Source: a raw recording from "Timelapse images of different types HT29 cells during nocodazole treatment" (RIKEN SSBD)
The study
The authors film cultured human HT29 colon carcinoma cells, which form apical cell-cell junctions poorly, while microtubules are depolymerised with nocodazole. The seven recordings comprise DIC movies and confocal movies of myosin light chain, F-actin (with or without alphaE-catenin siRNA) and a RhoA FRET biosensor.

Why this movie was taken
It is one field of a day-long experiment comparing control and nocodazole-treated cultures, and serves as the comparison for a paired treated field. That it is the untreated control is inferred from the acquisition folder's name and from comparison with the paired field; the archive gives both fields the same nocodazole title. Whether vehicle (DMSO) was added is not recorded. Greyscale is differential interference contrast (DIC), with no label, so no specific protein is reported. Single panel, full field, 512 by 512 pixels, 300 frames, 5 min apart by the archive's interval (the file has no per-frame times), from 0 to 24 h 55 min after the first frame. Pixel size is unknown. An image jump between frames 3 and 4 (10-15 min) is inferred to be handling of the dishes. The movie is the authors' 8-bit export, contrast unchanged.

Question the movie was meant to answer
How do the shape, arrangement and contacts of HT29 cells behave over about a day without nocodazole, for comparison with treated cells?

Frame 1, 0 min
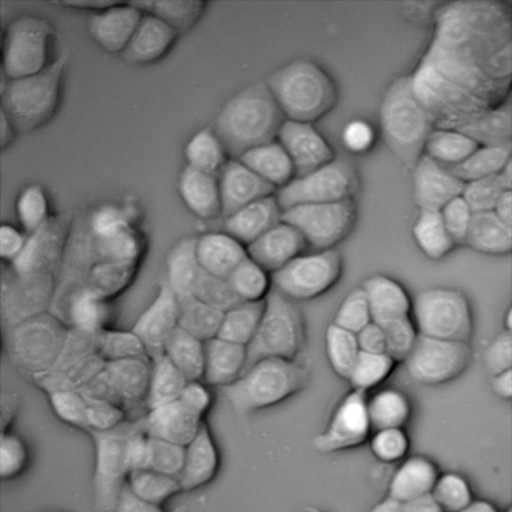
These are HT29 colon carcinoma cells, an epithelial line that grows as adherent islands. In epithelia generally, E-cadherin binds neighbours together and alpha-catenin links it to actin. RhoA-driven myosin II tensions the apical actin belt, pulling separate cells into a smooth, compact sheet. HT29 cells build these apical junctions poorly. Microtubules feed into this balance: in other cells, depolymerising them releases the RhoA activator GEF-H1 and raises contractility. The paired field tests that with nocodazole; this presumed control shows what the cells do with microtubules left intact.

At the start the culture is subconfluent, with islands from pairs to dozens of cells separated by bare substrate. Cells cohere but keep their individuality: in the central island most bulge as separate domes with deep grooves between them, and several meet only along part of their sides, consistent with weak apical junctions, though DIC cannot show the junctional proteins. Packing is uneven, since the cells just below fit together more tightly and those at upper right heap into a thick mound whose borders are hard to trace. Some edge cells spread thin skirts onto the substrate. Most cells show an interphase nucleus with nucleoli; the few bright, round cells may be mitotic, loosely attached or dying, which one frame cannot settle.

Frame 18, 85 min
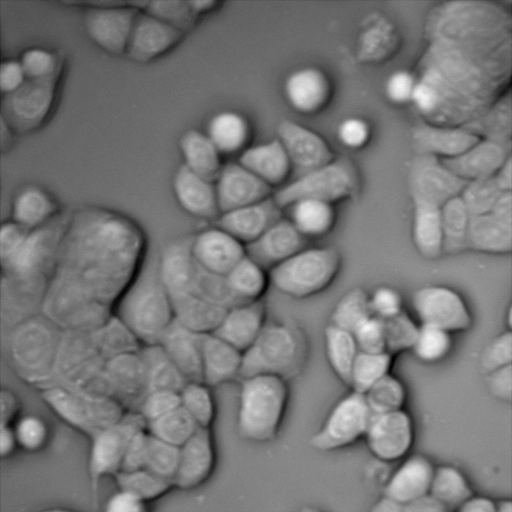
The culture is cycling, with several cells in mitosis at once. The cell beside the upper-right mound rounds by 15 min, stays spherical for about 40 min, elongates by 70 min and is two round daughters at 85 min. A cell at upper left and one in the small ring also round by 15 min, and each is a pair by 55 min. These divisions imply working spindles, which fits microtubules being intact.

In the central island, one cell balls up between 40 and 55 min, and the two large, flat cells at its top follow between 70 and 85 min, probably entering mitosis. In other cells, RhoA-driven cortical myosin and osmotic swelling power this rounding. Here gaps open around the rounded cells, consistent with weak cohesion.

The lobed mound at left smooths into one dome by about 30 to 40 min, so local compaction occurs without nocodazole. The isolated bright cell never divides or spreads, so it is probably poorly attached or dying.

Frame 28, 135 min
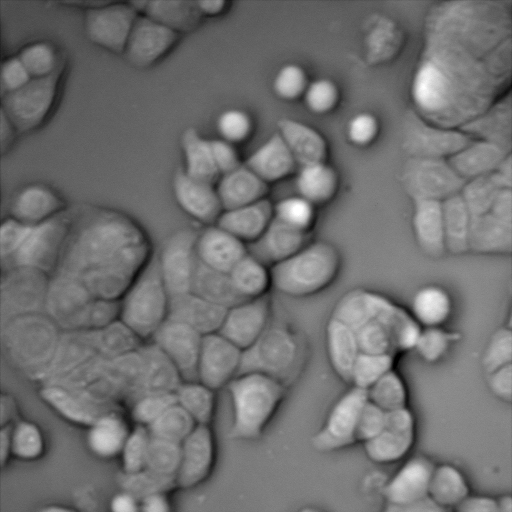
The probable mitoses noted earlier are confirmed. The left of the two rounded cells at the top of the central island has divided by 110 min and the right by 120 min, within about an hour of rounding. One left-hand daughter settles back against the island, while its sister and the right-hand pair stay round and detached, so re-adhesion is uneven. The island's first ball turns ragged at 105 min and is then a smaller, brighter body overlapping a dimmer one; its outline shrinks by about a third, as in the clean divisions, so it probably divided with daughters stacked in depth.

Thin projections appear on daughters around division and are gone by 135 min in the two families at the island's top. Beside the ring, two flat cells have balled up by 80 and 105 min, and at 135 min the lower is dividing, with a similar projection. In other cells, polar blebs vent pressure during cytokinesis, so these may be blebs, though DIC cannot distinguish them from other protrusions.

The elongated cell at the central island's right edge rounds between 85 and 105 min, opening a hole that its neighbours do not close by 135 min. That fits weak junctions.

Meanwhile the ring's upper cells gather into a smooth-edged cluster and the mitotic pair at upper right merges into its mound, probably through cadherin adhesion and actomyosin tension. The left mound becomes more lobed, suggesting that compaction is reversible.

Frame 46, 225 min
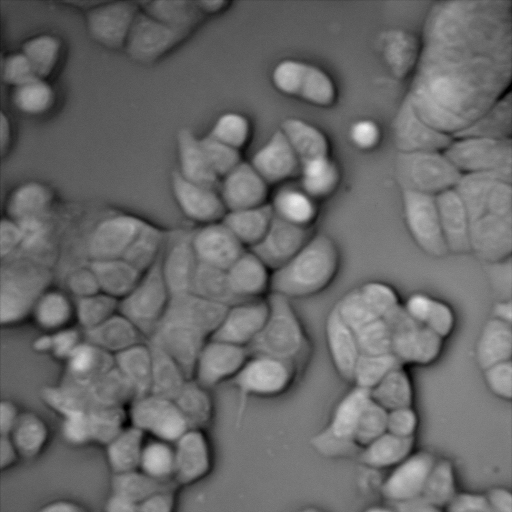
The left island loosens and comes apart, showing that the control's compaction is reversible. Its mound flattens and individual cells become distinct between 180 and 225 min, while the flat cells along its outer edge pull in or round up, leaving a bare notch. Mitosis contributes: one edge cell rounds by 165 min and is a pair by 185 to 195 min. Another rounds by 175 min, shows a cleft at 220 min and is an irregular, lobed group at 225 min, so it is probably dividing with blebs, though death is possible.

Re-adhesion continues elsewhere. The detached sisters above the central island join each other along a broad contact, and the lone left-hand daughter rejoins the island. The ring's second round neighbour divides at 165 to 170 min, its daughters covered in fine, bleb-like projections, and both gather against the cluster, consistent with cadherin contacts forming under actomyosin tension.

At the central island's hole, the bright ball left after the ragged moment at 105 min shows no second body, so its probable division stays unconfirmed. The formerly elongated cell beside it carries a small bright body over a dim one from about 165 min, so it may also have divided with daughters overlapping in depth. A cell below retracts its tail, leaving a thin strand, probably a retraction fibre.

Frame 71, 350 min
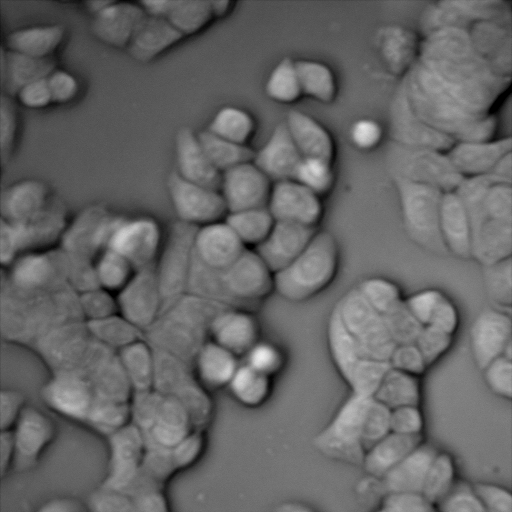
The left island's loosening proves temporary. Its rounded edge cells and the irregular, lobed group flatten back in by about 265 min, and by 290 min a smooth, inward-curving edge replaces the notch. Actomyosin tension along reconnected margins could produce that edge, and the group's recovery argues against death. Opposite changes coexist: two bright domes rise from the left mound by 265 to 285 min, and the smooth upper-right mound becomes lobed between 330 and 350 min, so local tension or adhesion probably changed there.

Division continues. At upper left, the round cell is a pair by 275 min. Below the central island, one round cell divides by 265 min; its neighbour, round from 240 min, becomes lobed at 325 to 330 min, and a flattened cell lies there at 350 min, probably one of its daughters.

The cell that lost its tail rounds by 255 min and turns ragged at 285 min; its skirted neighbour rounds by 280 min and turns ragged at 320 min. Each is then a smaller ball, its outline about 25 and 40 percent smaller, as in visible divisions here, so both probably divided with a daughter overlapping other cells. Two more cells draw into balls by 320 min, and the four now touch only narrowly, as weak cohesion predicts. The ball in the central island's hole respreads into a broad, mottled mass that fills it, which could be one cell or two overlapping daughters.

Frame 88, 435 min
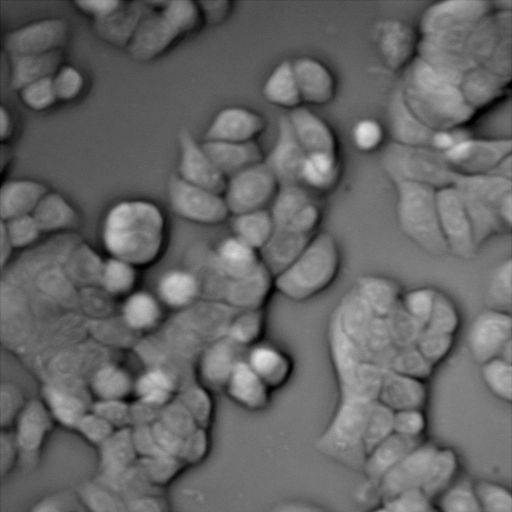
Several left-island cells lose their spread shape within minutes, fast enough to imply cortical contraction with loss of adhesion rather than migration. The thin cell bridging to the central island rounds by 380 min and its teardrop neighbour by 390 min; both remain undivided. With the bridge gone, the gap between the islands widens. Deeper inside, a narrow cell rounds by 390 min and a probable neighbour by 405 min; the first is cleft from about 420 min, so it is probably dividing. The others may be mitotic or merely detached.

At the island's top, a ragged, blebbing mass becomes lobed by 380 min, smooths by 405 min, then shows internal partitions. It is far wider than the rounded cells, so it is probably a compacting cluster, though multipolar division of a giant cell is possible.

Elsewhere, the upper-right mound pulls away from the flat cells below, while mounds at far left flatten. Contraction and relaxation thus remain local. The mass that respread into the central island's hole resolves into two abutting bodies by 415 min, which fits a division completed earlier with daughters stacked. The top cell of the rounded foursome becomes irregular at 390 min; a flatter cell soon lies there, so death looks unlikely.

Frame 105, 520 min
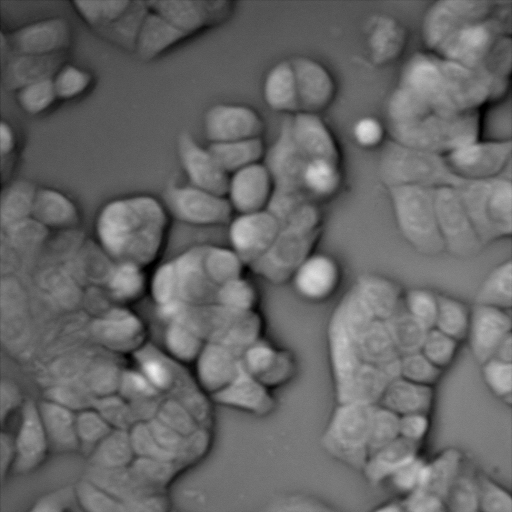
The cells bridging the left and central islands contract together, suggesting that actomyosin tension can spread through linked neighbours. Their flat sheet draws into a domed, lobed cluster mainly between 465 and 480 min, tearing away from the central island as it does so. It rounds further by 520 min with several cell boundaries still visible, so its cells compact without fusing into one smooth outline. Fast cortical contraction fits this better than migration, with microtubules presumably intact.

Mitosis contributed to the earlier loss of the bridge: the teardrop cell has divided by 450 min, and its daughters part, one joining each side of the gap. The bridge cell probably divides by 480 min before merging into the cluster. Deeper in the left island, the second of the two inner balls breaks into two bodies at 475 to 480 min, while the first keeps its cleft without its halves parting.

At upper right, the mound breaks into lobes by 450 min, then its lower part regathers into a rosette by 520 min. The large rounded mass becomes more lobed, favouring a cluster over one giant cell. The central island's lower-right cell rounds between 480 and 490 min, perhaps entering mitosis.

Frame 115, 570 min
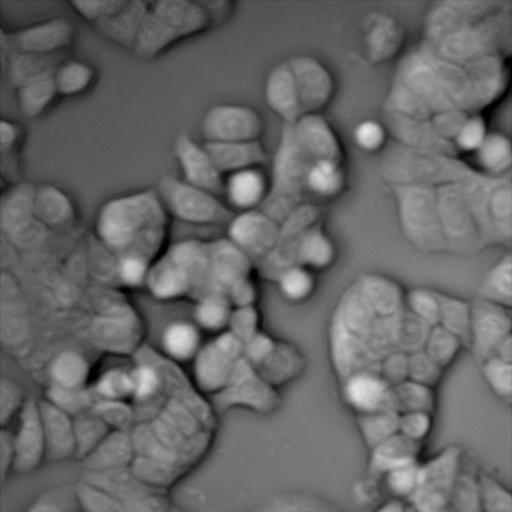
The lower half of the central island breaks up along cell-cell contacts, the clearest sign yet that weak junctions yield under strain. One edge cell rounds out of the mass by 530 min. Between 545 and 555 min a seam across the island opens, and by 570 min only a few small, rounded cells with narrow contacts link the two parts. Neighbours rounding up probably pull on these contacts, with actomyosin tension beating adhesion; no junctional protein is visible to test this.

Mitosis accounts for some of the rounding. The cell at lower right, round since 490 min, is cleft at 530 min and two daughters at 535 min; by 570 min one is settling against the island while its sister stays round. The oval cell in the middle also balls up by 530 min but has not divided. Others round beside the upper-right mound, in the right-hand island and within the left island, where a hole opens by 545 min; their fate is unclear.

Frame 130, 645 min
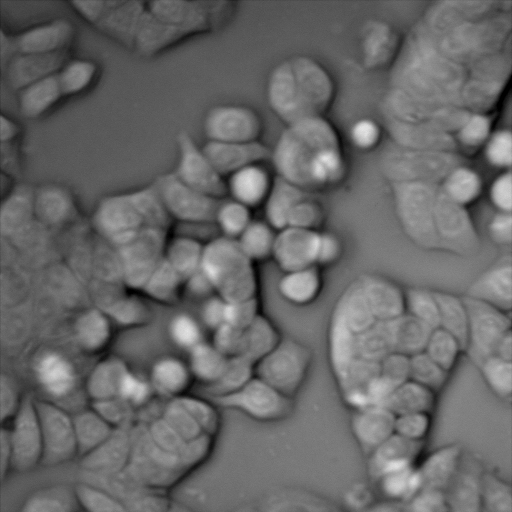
The central island is now exchanging neighbours rather than simply breaking up. By 595 min its compact middle cluster separates into distinct cells. The left-hand ones reach the neighbouring cluster by about 610 min and rebuild a bridge toward the left island, while the others contract into a dome above a chain of cells that keeps the lower half attached. Weak junctions evidently let cells part and re-adhere within an hour, presumably as actomyosin tension shifts.

Two divisions occur here. The edge cell that rounded by 530 min turns ragged at 600 min and is a smaller bright ball by 605 min. The domed cell just below the oval one divides between 615 and 620 min; its daughters stay round and barely touch. The oval cell itself is still a single ball about two hours after rounding, longer than the roughly 35 to 75 min seen in other divisions here, so its mitosis is slow or uncertain.

The flat cell forming the left island's edge beside its hole abruptly lets go at 595 to 600 min and is a ball by 605 min, opening the hole to the gap. Cortical contraction and loss of anchorage could explain this, perhaps on entering mitosis.

By 645 min the upper-right mound has become smooth-edged, while flat cells below it round up or pull away, and the central island's upper cells contract into a dome. Rounded cells in the left and right islands turn ragged, so cytokinetic blebbing or death is possible.

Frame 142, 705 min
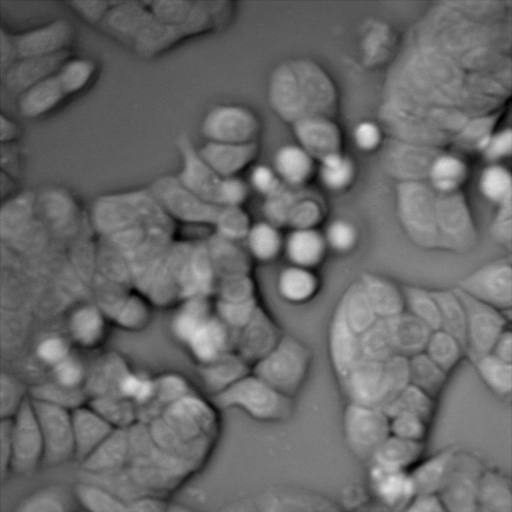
The central island divides in two mechanically: its right side loses cohesion while its left side knits together. The dome formed by its upper cells collapses between 645 and 655 min into a tapered cell, a ball and a bright, lobed cell. Compaction evidently did not stabilise their contacts, and fast separation suggests cortical contraction overcame weak adhesion. The cell below balls up over the same interval and stays round, so several right-hand cells barely touch. By contrast, the middle dome flattens into the left cluster, strengthening the bridge, probably as cadherin contacts re-form. Rounded cells beneath it gather in a pile that is out of focus, so probably above the substrate.

Mitosis continues. The oval cell, round since about 525 min, finally elongates at 695 min and is two daughters by 700 min, nearly three hours after rounding; a slow spindle checkpoint could explain the delay, but DIC cannot show it. The left island's ragged ball becomes a pair by 680 min, favouring division over death. A ball near the upper-right mound shows a cleft from 685 min, so it is probably dividing. Another beside the hole turns ragged at 675 min and rejoins the lower-left cells by about 700 min, and the right island's ragged edge smooths, arguing against death there.

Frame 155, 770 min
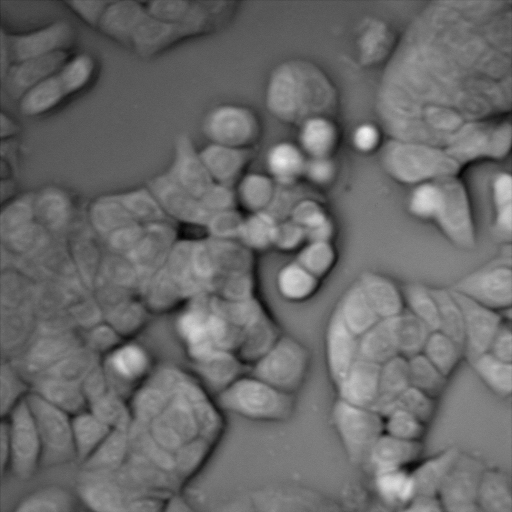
The right side of the central island, nearly disconnected an hour ago, is re-adhering. Its middle ball divides between 705 and 710 min. One daughter joins the cells above, while the other presses against the lower ball by 740 min and shares a broad, straight contact by 750 min. The outermost ball also docks, so scattered spheres become a linked arc. Fast contact growth after division probably reflects new cadherin adhesion overcoming cortical tension, though neither is visible.

The left island also knits together: its bright pair flattens by about 740 min, a ball at the hole's edge divides at 715 min with both daughters flattening, and spreading cells narrow the hole. The bright, cleft ball there, sharpest from 725 min, is not a new mitosis: it traces back to the narrow cell that rounded by 390 min and was cleft from about 420 min. It may be a daughter pair that never respread, or a division that stalled.

Beneath the upper-right mound, the cleft ball becomes a pair by 720 min and flattens, supporting division. One flat neighbour then domes by 740 min and rounds by 745 min, leaving the other tapered and a gap opening above them. The tapered cell at the central island's top also balls up by 720 min. Whether either is entering mitosis remains unclear.

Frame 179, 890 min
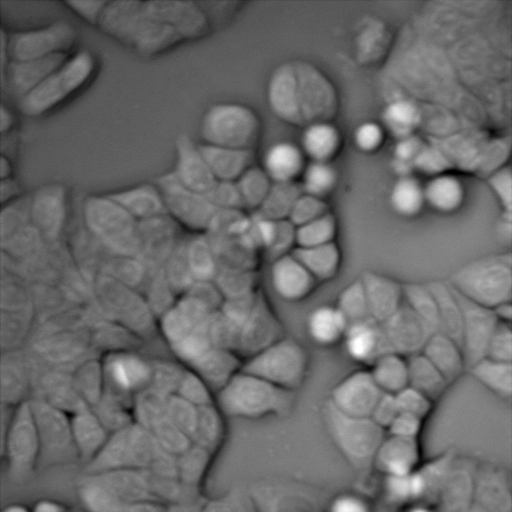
Weak cohesion fails abruptly in the right island. Its smooth outer edge holds until 790 min, but by 805 min one cell has rounded out of it and by 810 min a second is doming; both are balls by 830 min, and the neighbours below become separate, bulging cells. Such speed suggests cortical contraction plus loss of anchorage. Mitotic rounding could trigger it, but neither cell has clearly divided.

Beneath the upper-right mound, rounding also spreads between neighbours: the broad flat cell balls up by 810 to 820 min, the tapered cell by 830 min, and another at the mound's edge by 850 min. Mitosis explains part of it. The ball that rounded there at 745 min breaks into two lumps at 840 min, which then overlap, so it probably divides; the broad cell becomes lobed by 890 min, so it may be dividing with blebs or dying.

The central island does the reverse. Its arc of spheres packs into wedge-shaped cells with broad, straight contacts, and the hole to its left narrows to a slit by 890 min, probably through cadherin adhesion and spreading. The left island's cleft ball still has not parted or flattened, eight hours after its cleft first appeared, so a stalled division or daughters stranded above the sheet is likelier than an ordinary mitosis.

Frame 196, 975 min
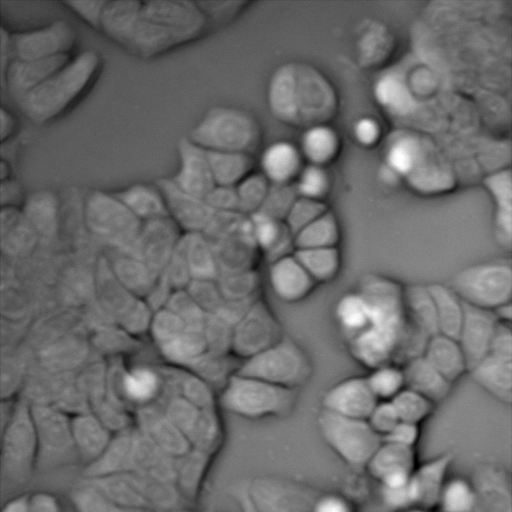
The cells that scattered beneath the upper-right mound are re-joining it, and mitosis accounts for at least one of them. The right-hand ball stays spherical until 930 min, is two bodies at 935 min and docks along the mound's edge as a smooth, flattening dome by 960 to 975 min, so its daughters re-adhere within about half an hour. The left ball elongates onto the lobed cell by 905 min, and their cluster smooths, which argues against death. The ball higher on the edge is two-lobed at 945 min and two bodies at 950 min, so it probably divides.

In the right island, the outer ball turns ragged at 900 min and is two unequal balls by 915 min, probably a division with blebbing. The second ball is also two-lobed at 900 to 910 min, then respreads. The wedge-shaped cells beside it lose their clear borders and are drawn into a lobed dome by 960 to 975 min, consistent with actomyosin tension compacting linked neighbours.

The central arc keeps its straight contacts. The left island's persistent ball loses its cleft between about 930 and 975 min; its halves may have come together, or one may have slipped into the sheet, which DIC cannot resolve.

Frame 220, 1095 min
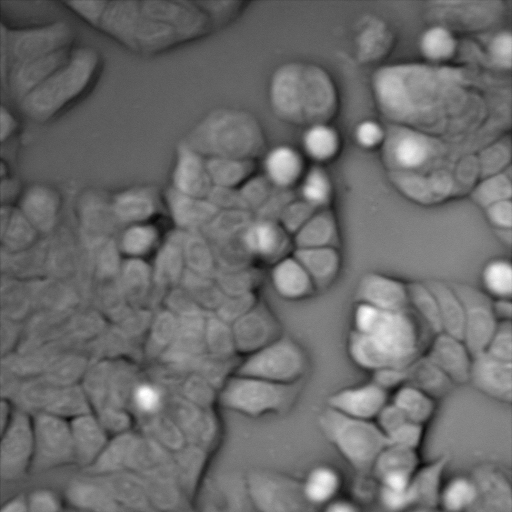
Re-adhesion now dominates around the upper-right mound. The cells that scattered beneath it knit into a shared, smooth lower margin with their borders still visible, while the mound's lobed left side compacts into a dome by 1095 min. Cadherin contacts under actomyosin tension probably drive both. Even so, one ball emerges at the mound's upper edge by 1005 to 1015 min and another later.

In the right island, the outer ball becomes two ragged bodies at 1060 min. This may be a division, or the overlapping daughters of the split at 900 min coming apart again, since a second mitosis so soon would be unusual; by 1095 min one remains against the compacting dome while the other seems to merge into the cell above. Below the dome, a cell that had rounded by about 900 min is two small bodies at 1015 to 1030 min, and both flatten by 1040 min, so it probably divides.

New rounding still strains contacts. The flat cell at that island's far edge slowly retracts, then is a ball by 1095 min, perhaps entering mitosis. Within the left island, a cell rounds between 1075 and 1095 min and a gap tears open beside it, so cohesion is fragile even in the packed sheet.

The left island's persistent ball, round for almost twelve hours and now a single bright sphere, shows no new division, making stalled mitosis, extrusion or death likely.

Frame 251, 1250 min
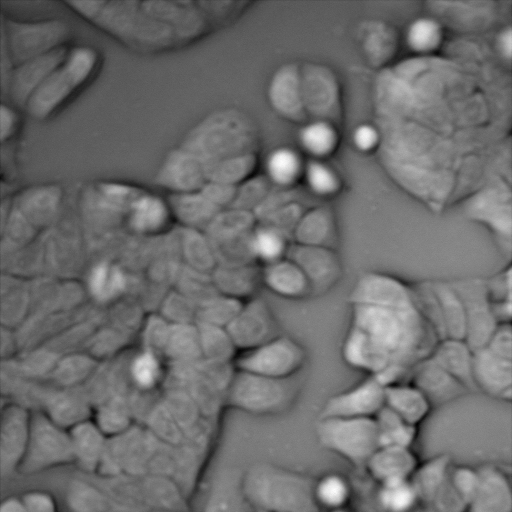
Compaction spreads through several islands without nocodazole. The upper-right mound changes most: its separate domes and bulging edge cells merge into one smooth-edged mass by 1225 min, with only faint cell borders and a pointed lower tip. Strengthening cadherin contacts under actomyosin tension probably explain this.

The left island repairs the tear around its rounded cell. The gap is still wide at 1120 min, narrows by 1145 to 1170 min and closes by 1200 min, leaving a smooth upper edge. Two cells beside it dome up meanwhile and become a bright, out-of-focus group by 1200 min, so they are probably squeezed above the closing sheet, though division is possible. The island's persistent ball turns oval and ragged by 1250 min, favouring death or extrusion, although late division remains possible.

Repair is not universal: gaps persist among cells at the island's lower left, while several balls above the central arc stay rounded. The ball at lower right becomes lumpy by 1120 min and then flattens, probably after dividing.

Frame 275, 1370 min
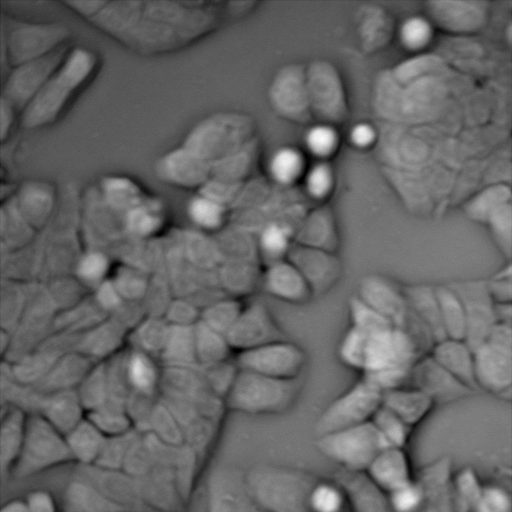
The left island's repair proves temporary, as its closed upper margin fails again beside rounding cells. The ball on that margin, round since about 1090 min, elongates by 1330 min, is two ragged bodies from 1335 min and joins the adjoining dome by 1370 min, so it probably divided late and its daughters re-adhered. Across the seam, a central-island cell rounds between 1310 and 1320 min, and a gap opens between the two. Deeper in the sheet, the bright group comes apart at 1345 min into a ball and flatter cells, with a hole between them. Cortical contraction probably overcame weak contacts at both sites.

Compaction also reverses elsewhere: the upper-right mound flattens and its cell borders reappear, clearly by 1350 to 1370 min, while the right island's dome becomes more lobed. Tension or adhesion probably shifts locally, as before.

The left island's persistent ball becomes a smoother, tapered body still without division, so its fate stays open; it looks dimmer at 1365 to 1370 min only because the whole image darkens. At the bottom, a ball that has been round for many hours shows a cleft again at 1365 to 1370 min, as it did near 1095 min without dividing, so this is weak evidence for mitosis.

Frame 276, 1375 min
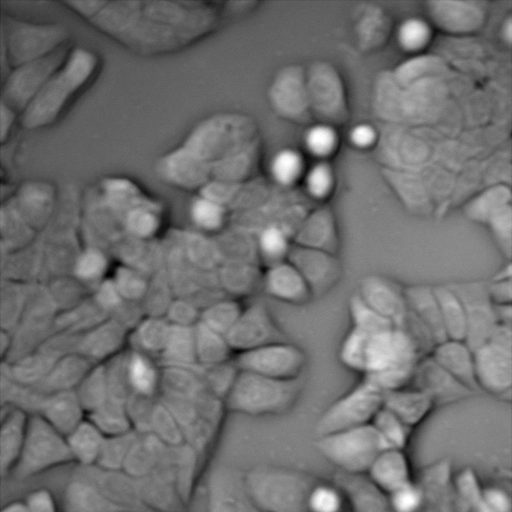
The daughters that rejoined the left island's dome are probably calming their surfaces after division. At 1370 min the dome's edge beside the open seam carries a lumpy, irregular group; five minutes later the lumps have given way to a smoother, rounded body with a clear outline, still pressed against the dome. In other cells, blebs are thought to retract as a new actomyosin cortex forms beneath them (PMC4632591), so a bleb-rich late division that is settling fits this speed. A change in the cells' height or overlap could also produce it, since only surface shape is visible here, and the whole image brightens in this interval.

A bright round cell beside the central arc keeps its small side lumps, so its surface has not settled in the same way.

Contacts do not recover as quickly. The seam stays open beside the rounded central-island cell, and the hole deeper in the left sheet persists. The ball at the bottom has not separated into two, so its division remains unconfirmed.

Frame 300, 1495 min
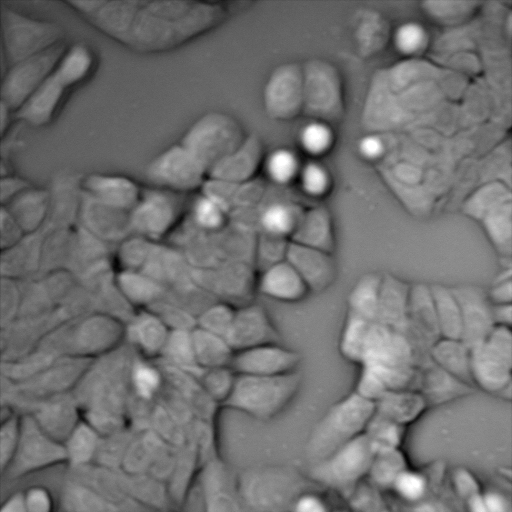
The left island re-knits, so its failed margin was again a temporary loss of cohesion. The rounded cell beside the deep hole dims by 1395 min and has flattened into the sheet by about 1435 min, apparently without dividing, so its rounding was probably reversible contraction or loss of anchorage. Its neighbours flatten too, though a small gap remains. The daughters on the dome spread toward the central island, narrowing the seam to a slit, probably through renewed adhesion and lamellar spreading.

Contacts loosen elsewhere. From about 1435 min a straight cleft separates the central arc from the flat cells to its left, and small gaps appear within the upper-right mound. The arc's bright ball shifts off a flat cell, so it probably lies partly above the sheet. Another ball and the left island's persistent ball turn ragged, leaving blebbing, late division or death open.

After a day, the presumed control has reshaped repeatedly without settling into one smooth, compact sheet, as weak junctions would predict.

